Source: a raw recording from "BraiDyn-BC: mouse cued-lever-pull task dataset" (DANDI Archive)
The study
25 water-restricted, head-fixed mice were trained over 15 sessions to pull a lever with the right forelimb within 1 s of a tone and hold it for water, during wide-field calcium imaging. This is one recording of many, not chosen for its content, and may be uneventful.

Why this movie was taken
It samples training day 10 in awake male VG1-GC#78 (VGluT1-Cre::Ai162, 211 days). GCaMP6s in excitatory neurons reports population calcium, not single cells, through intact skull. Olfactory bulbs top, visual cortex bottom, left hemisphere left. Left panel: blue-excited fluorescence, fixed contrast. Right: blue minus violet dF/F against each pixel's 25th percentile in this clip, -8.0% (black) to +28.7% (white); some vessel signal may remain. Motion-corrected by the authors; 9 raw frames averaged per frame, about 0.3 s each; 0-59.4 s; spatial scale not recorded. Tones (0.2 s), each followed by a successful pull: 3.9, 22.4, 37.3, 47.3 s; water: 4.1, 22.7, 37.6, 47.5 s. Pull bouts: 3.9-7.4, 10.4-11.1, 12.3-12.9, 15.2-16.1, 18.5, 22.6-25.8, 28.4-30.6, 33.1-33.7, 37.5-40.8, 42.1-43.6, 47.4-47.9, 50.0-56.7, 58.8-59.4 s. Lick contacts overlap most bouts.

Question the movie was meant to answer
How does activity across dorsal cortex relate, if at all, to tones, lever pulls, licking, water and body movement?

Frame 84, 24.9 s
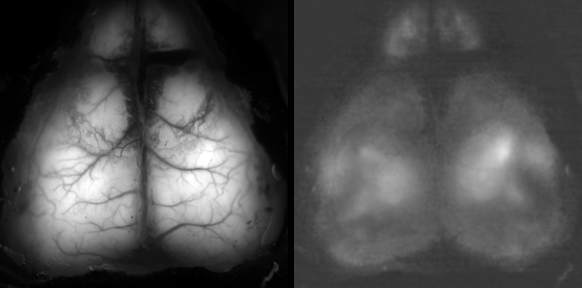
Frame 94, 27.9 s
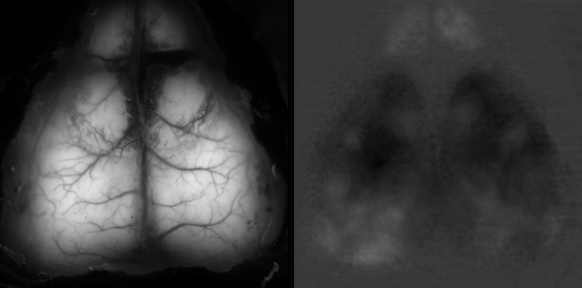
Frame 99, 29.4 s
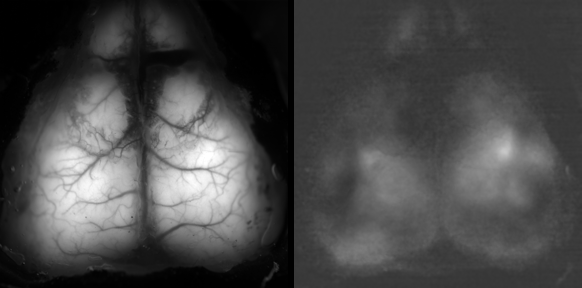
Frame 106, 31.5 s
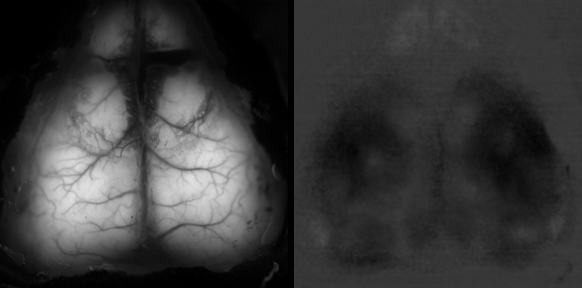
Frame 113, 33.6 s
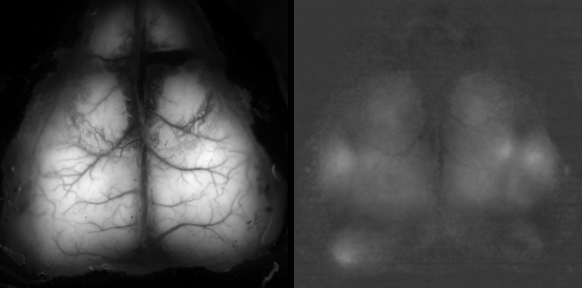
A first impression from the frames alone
The strongest forelimb-like response is on the side of the pulling limb. The lever is pulled with the right forelimb, so the left hemisphere should dominate, yet the right focus is stronger at 23.7-25.2, 29.4, 40.5, 43.5 and 48.9-49.2 s and reaches the display limit. Left-paw bracing or reaching is plausible; true ipsilateral limb coding or unequal expression are alternatives. The earlier notes report only a slight bias at rest, which favours something done during the task.

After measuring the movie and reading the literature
Stronger forelimb signal on the pulling-limb side
In one mouse the brain patch presumed to represent the left forelimb was brighter than its partner in 12 of 13 lever-pull bouts made with the right forelimb, but the same imbalance was there before training in 3 of 3 movement episodes without pulls, so the learned pull is not needed for it and its cause is untested.

What could not be tested comes first. No paw video, paw force or paw map is available here, so which limb moved, and whether the focus is forelimb cortex, are inferred. One test I could run did not support a movement-driven asymmetry: the right-minus-left difference follows the load sensor (r 0.46-0.82), but so does overall amplitude, and with amplitude removed the link is weak (r 0.15-0.43, p 0.10-0.23).

The observation itself is real. The right anterolateral tip exceeded its mirror partner by 7-13 dF/F points at the listed times measured and in 12 of 13 pull bouts, while the medial part of the same patch was symmetric. It survives without violet subtraction, in absolute fluorescence and with the brightest pixel instead of a fixed disc. It has limits: the first rewarded bout was left-dominant (27.1 v 21.7 at 4.8 s), left exceeded right in 14 of 83 active frames, and the presumed face region shared the bias (ratio 1.32).

The task-based argument fails. The first reader took the bias to be slight at rest. In the same mouse, before training and with no detected pulls or licks, the right tip reached 20.8 against 12.9 during movement, medial patches being equal at 27.0, with right higher in 3 of 3 movement episodes. Training day 7 shows it in 15 of 16 bouts. Three other mice show no consistent right bias (right larger in 43-59% of active frames), although some disc positions favoured the right. I therefore claim it for this one mouse, in 3 of 3 clips.

Two causes remain close. The right tip is 13-15% brighter at baseline in all three clips, and a fixed gain would explain 28-40% of the difference. But a single gain does not fit the rest: the right/left ratio spans 0.86-2.31 in active frames against 0.80-1.19 for the medial pair. A left paw pressing or shifting on its immobile rest would supply a variable signal; the study's near-zero correlation of left-paw position with the lever (0.05) argues against reaching, less against static pushing. True coding of the pulling limb is least attractive, since no pull is needed and ipsilateral paw responses in rat are smaller and later.

The source paper does not report this in the parts read. The nearest paper, PMC9671502, already shows frequent left-paw movements with right upper-limb cortex activity in a right-paw lever task. What is left is one animal's bias that predates training, and a caution: the brighter hemisphere does not tell which limb was trained.

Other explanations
(1) Mainly a fixed right-left gain difference (expression, skull clarity, background), about 33%. For: right baseline 1.13-1.15 times brighter in 3 of 3 clips of this mouse; amplitude explains 28-40% of the difference and the load link weakens once it is removed; matching SDs leaves 10/13, 8/16 and 2/3 events right-larger. Against: left wins in 14/83, 12/85 and 9/65 active frames; ratio varies far more than in the medial pair; baseline ratios in other mice (1.10, 1.07, 0.77) do not predict their response ratios (1.07, 0.97, 1.00).
(2) True response to the right, ipsilateral limb, about 8%. Against: present with no detected pulls in 3/3 rest episodes; larger, not smaller; no lag resolved at 0.3 s sampling. Rat ipsilateral paw responses are smaller and later.
(3) Training or task effect as the sole cause, about 2%: contradicted by the pre-training clip.
(4) Left-right flip of this mouse's images, about 4%: metadata says left on left; other mice give only weak orientation support (onset right>left 3/12, 1/5, 4/8).
(5) Vessel, tilt or placement artefact, about 3%: checks.

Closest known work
Nearest: PMC9671502 (opened, passages): mice pull a lever with the right paw under widefield imaging; left-paw movements are very common and right-hemisphere upper-limb cortex rises around isolated left-paw movements. Same: right forelimb cortex active in a right-paw lever task. Differs: the passages do not compare hemispheres or report right above left. Left as new here: one mouse's right-above-left bias, already present before training. 
PMC13485463 (opened, passages): mouse forepaw force fMRI; largely bilateral cortex, no laterality effect (p=0.3), attributed partly to both limbs taking part; no ipsilateral excess. PMC3400596 (opened, abstract/introduction passages): rat ipsilateral paw responses smaller and later. PMC10097678 (opened, passages): silencing contralateral but not ipsilateral forelimb S1 impaired limb-position discrimination. PMC12370711 (opened, passages): bimanual lever training; no such imaging result in what was read. PMC6824843 (not opened, abstract only): ipsilateral limb signals in monkey M1.

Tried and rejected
Could processing have made it? Violet subtraction: no, blue-only ratio 1.25-1.42 in 3 clips. Division by baseline: no, absolute change is larger still, 1.43-1.61. The 25th-percentile baseline is per clip and per pixel; the bias appears in 3 clips with separate baselines. Averaging 9 raw frames (0.3 s) cannot create a left-right difference but hides any short lag. Excerpting: three one-minute clips could misstate the mouse's usual bias, and the main clip's first bout goes the other way. Wide-field depth blur and skull or angle differences can create a fixed gain and are not excluded. Display clipping touches few frames and lowers the gap. Placement: window maximum agrees, jittered ranges touch. Whole-hemisphere gain: medial, visual and olfactory regions do not share it, face and slightly motor regions do. Rejected: the first reader's 'only slight bias at rest', and my own earlier inference that the load correlation shows movement drives the asymmetry.

